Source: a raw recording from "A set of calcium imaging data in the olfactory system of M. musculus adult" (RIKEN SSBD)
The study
In vivo two-photon GCaMP imaging of the adult mouse olfactory system, from sensory neurons to mitral/tufted cells, comparing activity during nasal airflow (natural breathing, artificial sniffing or continuous flow) and during odors at several dilutions.

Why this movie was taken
It is one trial of a series pairing benzaldehyde or valeraldehyde with periodic or continuous airflow. Here: valeraldehyde 1:100 (inferred from the label) with periodic airflow, one artificial sniff per 0.6 s (inferred). The tissue is olfactory bulb, mitral/tufted cells (dendrites in glomeruli, inferred); GCaMP variant not recorded. Both panels show the same 509 x 24 µm strip, 0.66 µm per displayed pixel. Top: fluorescence, gray, lightly smoothed. Bottom: dF/F against the mean of 47-52 s, blurred: black no change, red +30%, yellow +80%, white +150% or more, blue -25%, cyan -50%. Frames are 0.106 s apart, each the mean of 3 scans, covering 47.0-68.8 s of a 76 s recording. Stimulus and breathing times are not recorded; odor onset at about 54 s is inferred from sampled trials of the series. No motion or bleaching correction. Not chosen for its content; it may be uneventful.

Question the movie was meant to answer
Does fluorescence along the strip change with the sniff cycle or during the odor period, and if so where, when and in which direction?

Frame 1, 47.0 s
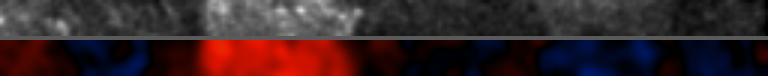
This strip crosses the glomerular layer of the olfactory bulb, where GCaMP probably reports calcium in the dendritic tufts of mitral and tufted cells. In the mouse, sensory neurons carrying the same odorant receptor converge on one or a few glomeruli, release glutamate there and drive the tufts of that glomerulus's own output cells. Periglomerular and short-axon interneurons then restrain these cells and their neighbours. Air entering the nose can itself excite some sensory neurons, which respond to mechanical pressure as well as to odorants (PMC12506969), so a glomerulus may follow the sniff rhythm in clean air. The trial tests how valeraldehyde changes that activity during artificial sniffs about 0.6 s apart.

Odor has probably not yet arrived, but the tissue is not uniformly quiet. One compartment about 100 µm wide, the size of a glomerulus, is the brightest and sits roughly 25% above its own 47-52 s mean across its full width, with fairly sharp edges. Its tufts therefore seem to be active together, while neighbouring territories stay near baseline or slightly below, within what noise could produce. I suspect an airflow-driven or spontaneous burst; only repetition at the sniff interval would favour the former.

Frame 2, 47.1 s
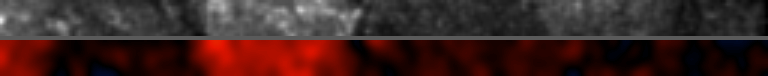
The active glomerulus keeps most of its calcium over this tenth of a second, still about 20% above its own mean, although the elevation has weakened toward the side facing the longer, dimmer stretch of the strip. Persistence alone does not show that its mitral and tufted cells are still firing, because GCaMP and dendritic calcium clear over hundreds of milliseconds, so this may be the start of decay after an earlier burst.

Elsewhere, territories that were slightly below baseline have moved to or just above it, and the tissue at the strip's end nearest the active glomerulus has risen further, to about 15%. A weak input shared by many glomeruli, such as one inhalation, could do this, but so could slight tissue movement or noise, and a single frame cannot separate them. The earlier below-baseline patches were therefore too brief to count as sustained inhibition around the active glomerulus.

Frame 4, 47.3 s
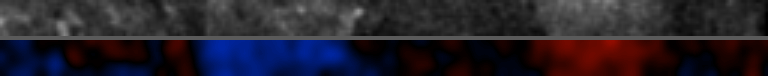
The two glomeruli are now active at different times. In the first, tuft calcium falls from about 20% above its mean to about baseline, then to roughly 10% below, all within about 0.2 s. As it falls, a second glomerulus about 85 µm wide, beyond the dimmer stretch, rises by about 10% across its width and holds. The tissue at the end near the first glomerulus also drops, slightly later.

Tuft firing in the first glomerulus has probably stopped or slowed sharply. The dip need not mean inhibition: the 47-52 s mean includes any active peaks, so this could simply be the trough between bursts. The opposite changes fill separate glomeruli while bright structures stay in place, which argues against sideways movement, though not a focus shift. In other bulb recordings, glomeruli follow the sniff rhythm in a glomerulus-specific way that supports phase coding (PMC12506969); that, or lateral inhibition, could produce this lag. Repetition near 0.6 s is still needed.

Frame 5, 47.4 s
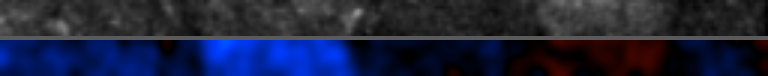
Tuft calcium in the first glomerulus is nearing its floor, at about 20% below its own mean across the full width. The fall is slowing: this step is smaller than the earlier ones, as expected when firing has stopped or nearly so and the remaining calcium is being cleared. A trough this deep is informative, because one isolated burst would barely raise a five-second mean. Either this glomerulus is active repeatedly or for long periods within 47-52 s, or it is being inhibited below rest; I favour repeated bursts.

The second glomerulus is now declining too, from about 10% above its mean to roughly 5% and patchy, so its rise was brief and ended later than the first's. The tissue at the end near the first glomerulus drops to about 10% below its mean. This broad decline fits the waning of a shared airflow input that reaches glomeruli at different phases, though a slight focus shift could contribute.

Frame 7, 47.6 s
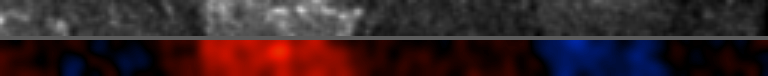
The first glomerulus is bursting again, about 0.6 s after its earlier high. Tuft calcium climbs from about 20% below its mean to just above baseline, then to about 20% above, all within 0.2 s and across the full width. Measured from the trough, fluorescence rises by roughly half, so its mitral and tufted cells were probably recruited together by a fresh volley of sensory input. This return supports reading the dip as a trough between bursts. The interval fits airflow drive in presumably odor-free air, though one repeat is not yet proof of rhythm.

The second glomerulus moves the opposite way, from about 5% above its mean to nearly 10% below. Its decline began before the first glomerulus rose, so this burst cannot have started it; a different sniff phase is the simpler explanation, with inhibition perhaps deepening the fall. The tissue at the end near the first glomerulus recovers later and only to about baseline. Fixed bright structures and opposite signs make a shared focus shift less likely.

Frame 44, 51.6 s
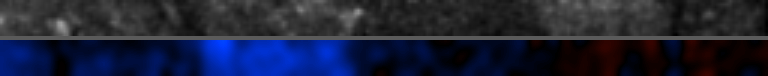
The first glomerulus is still bursting about once every 0.6 s with only slightly reduced depth, so the difference between these two moments is sniff phase and not a loss of activity. In the latest cycle, tuft calcium climbs from about 20% below its mean to nearly 20% above within 0.2 s, then drains over about 0.3 s to the same floor. Its peak falls close to six sniff intervals after the 47.6 s burst. That supports pacing by airflow in presumably clean air, with little sign of adaptation, and makes inhibition below rest unnecessary to explain the troughs.

The second glomerulus repeats its lag, lowest as the first fires and about 5% above its mean about 0.2 s after that peak. Its sensory neurons probably respond later in the sniff, though local inhibition may shape the delay. The tissue at the end near the first glomerulus cycles more weakly, peaking with it or slightly later, so airflow drive probably reaches several territories.

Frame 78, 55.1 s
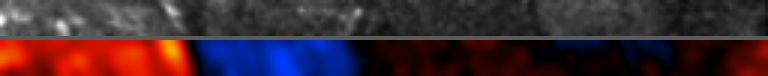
Valeraldehyde has probably reached the nose, because the territory at the strip's end beside the first glomerulus now responds strongly. From near baseline, its calcium jumps to roughly 40% above its mean within about 0.1 s, peaks at 60-100%, then falls to 20-35%. Fixed structures argue against movement. Its tufts probably belong to a glomerulus whose receptor detects valeraldehyde. The far end also rises, by about 30%, and the dim stretch by about 15%, so weaker recruitment spreads along the strip.

The first glomerulus is cut short instead. After a normal burst at 54.3 s it reaches only about 7% some 0.3 s later, an interval short enough to suggest that sniff timing shifted as odor came on. It then drains as its neighbour climbs, to a floor no deeper than before odor, and no further burst appears. Lateral inhibition through periglomerular or short-axon cells could abort its activity, but so could weaker sensory input, and its decline starts as the neighbour first rises. The second glomerulus now peaks with or just after that small burst, at about 20%, having lost most of its lag; odor may recruit its sensory neurons earlier and more strongly. Only one odor-period cycle is resolved here.

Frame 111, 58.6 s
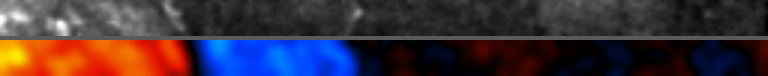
The first glomerulus has stopped bursting: over the first odor sniffs its tuft calcium sank further, and through a whole sniff cycle it now stays about 25-30% below its mean, below its clean-air trough of about 20%. Without bursts to refill it, calcium probably drains lower than it could between clean-air sniffs. Airflow drive has not failed, because the second glomerulus still swings from about 5% below its mean to 15-20% above. Valeraldehyde therefore seems to silence the first glomerulus selectively. Interneurons driven by the odor-activated neighbour could inhibit its tufts or sensory terminals, but the odor could also suppress its receptor neurons directly; the frames cannot separate these.

The neighbour stays odor-driven, now falling only to roughly 10-30% above its mean before climbing to 50-110%. Calcium thus incompletely clears between sniffs, or some input persists. Its outer part rises about 0.1-0.2 s before the part bordering the first glomerulus, so this 125 µm territory, which I treated as one glomerulus, may contain two. The far end reaches only 5-10%, and the early rise of the dim stretch is gone, so the wider recruitment has largely faded, perhaps through adaptation.

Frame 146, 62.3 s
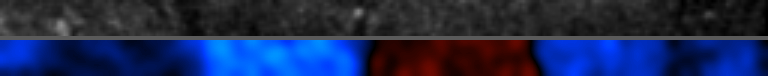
Valeraldehyde drive has probably ended, leaving the bulb partly suppressed rather than back at its clean-air state. The odor-activated neighbour kept its sniff-locked peaks until about 60.4 s, then lost them within about a sniff, and its tuft calcium now moves only between about 15% below its mean and roughly baseline. So abrupt an end fits odor clearance better than adaptation. The first glomerulus, silent at 58.6 s, is bursting weakly again, rising from about 30% to 15-20% below its mean, then draining back. Recovery alongside the neighbour's collapse fits release from lateral inhibition, but odor clearing from its own receptor neurons would look the same.

The second glomerulus has instead lost its rhythm: within about 0.5 s of the neighbour's collapse it sank to about 20% below its mean, and it stays there, far below its earlier troughs. The far end likewise settles about 14% below its mean. Fatigued sensory input or lingering inhibition could explain this. Uniform bleaching is unlikely, because the dim stretch between these glomeruli remains close to its own mean. At 62.3 s that stretch rises by about 7% across its full width as the first glomerulus reaches its trough, but for only 0.2-0.3 s, too small and brief to assign a cause.

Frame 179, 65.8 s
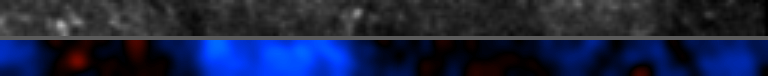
The bulb is returning toward its clean-air pattern, but with weaker sniff-driven bursts. In the first glomerulus, tuft calcium now rises from 25-30% below its mean to about 10% below within about 0.1 s, then drains. This floor is somewhat deeper than the clean-air trough, and the burst has only about half its former size. Fewer output cells or spikes per sniff, from fatigued sensory input or lingering inhibition, would lower both the peak and the calcium left between bursts; bleaching could add to a lower floor, but not to the burst's weak start at odor end and its growth since.

The second glomerulus has regained a faint rhythm and its lag, moving from about 15% below its mean as the first fires to about 5% below some 0.2 s later. The neighbour's inner part peaks slightly after the first at only about 10% above its mean, consistent with airflow drive after the odor has cleared.

The dim stretch stays near baseline as the first glomerulus drains, so its 62.3 s rise was not a steady part of each sniff.

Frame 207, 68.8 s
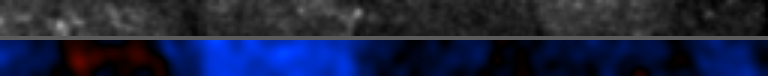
The sniff-paced pattern is back, but the first glomerulus has not regained its strength. Across this cycle its tuft calcium climbs from 25-30% below its mean to about 10% below within 0.2 s, then drains. That swing is no larger than at 65.8 s and roughly half of the clean-air one, over a floor that is still slightly deeper than before odor. Each inhalation therefore still recruits its mitral and tufted cells, but more weakly; lasting inhibition or less sensory drive could explain this.

The second glomerulus has its opposite phase back: it is about 13% below its mean as the first peaks and about 5% below some 0.2 s later. Its loss of rhythm at 62.3 s was thus temporary, although its mean level is still depressed.

The inner part of the neighbour cycles from slightly below its mean to about 5% above, peaking 0.1-0.2 s after the first, while its outermost part stays below baseline throughout. This differing recovery supports the suspicion that two glomeruli share this territory. The dim stretch and far end show no clear rhythm, and the far end remains about 10% below its mean.

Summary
In the bulb, each glomerulus gathers input from sensory neurons that share one receptor and passes it to mitral/tufted tufts, while interneurons restrain these cells. Airflow and odor can both drive that input. In presumably clean air (47.0-54.3 s), the first glomerulus burst about every 0.6 s, its tuft calcium swinging from about 20% below its mean to 15-25% above. The second glomerulus responded more weakly, about 0.2 s later.

The odor response of the neighbouring territory lasted from about 54.7 to 60.6 s. Its tufts were active in ten sniff-locked peaks on a raised floor, with little adaptation in its outer part and a fall of about a third in its inner part, and the response ended within about a sniff, which favours odor clearance. The dim stretch and far end rose by about 15% and 30% in the first odor sniffs, then faded. The first glomerulus managed one small peak at 54.6 s, then fell silent, while the second kept cycling more strongly. When the odor response ended, the first glomerulus resumed weak bursts within about a sniff, while the second sank to about 20% below its mean and lost its rhythm for about 2 s. By 65.8-68.8 s both were rhythmic, but the first had regained only half of its swing.

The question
Yes, on both counts. Sniff-cycle changes are clear in the first glomerulus, which rises and falls about every 0.6 s (peak at 47.0 s, troughs at 47.4 and 51.6 s), and weaker, later in phase, in the second. During the probable odor period, the neighbour rises with each sniff to 50-110% by position (55.1 and 58.6 s), the second glomerulus peaks at 15-20% instead of 5-10%, the dim stretch and far end rise briefly, and the first glomerulus loses its bursts and sinks to 25-30% below its mean (58.6 s). Afterwards the second glomerulus and the far end fall below their clean-air troughs. The detector offset is not subtracted, so true fractional changes are larger. A second valeraldehyde trial of the same strip repeats this pattern, and the 0.6 s rhythm before odor is absent in continuous-flow trials, which supports airflow pacing. The movie answers where, when and in which direction clearly, but the cause only partly: stimulus and breathing times are unrecorded, and no odor-free trial was compared.

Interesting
1. Odor silenced the glomerulus most responsive to airflow, while another kept its rhythm. I am sure of the silencing, not of its cause. With benzaldehyde the inner neighbour is driven harder, yet the first glomerulus keeps bursting, so that neighbour's activity alone is not enough. In continuous flow, valeraldehyde excites the first glomerulus at first by 10-20%, so pure suppression of its receptor neurons does not explain it easily either. Strong lateral inhibition comes from only about 5% of surrounding glomeruli on average (PMC6367436), so a specific inhibitory source remains possible. Imaging sensory terminals and output tufts together, with and without GABA blockers, would help separate these.

2. The first glomerulus stayed at about half strength 8 s after the neighbour's response ended. Lingering inhibition or fatigued input could do this. Drift or bleaching is unlikely, because structures stay in place and the same glomerulus regains full swing within a few seconds after benzaldehyde. Longer recordings would show when it recovers.

3. At odor end the second glomerulus dropped to about 20% below its mean and the far end to about 14% below, and both recovered slowly or not at all. The same drop follows valeraldehyde in continuous flow, where there are no clean-air bursts to lose, so it is probably a fall below resting activity, through post-odor inhibition or depressed sensory input. I am fairly confident of the drop. Varying odor duration would show whether it scales with the preceding response. The brief 7% rise of the dim stretch at 62.3 s is less secure, because a similar blip occurs before odor in another trial.

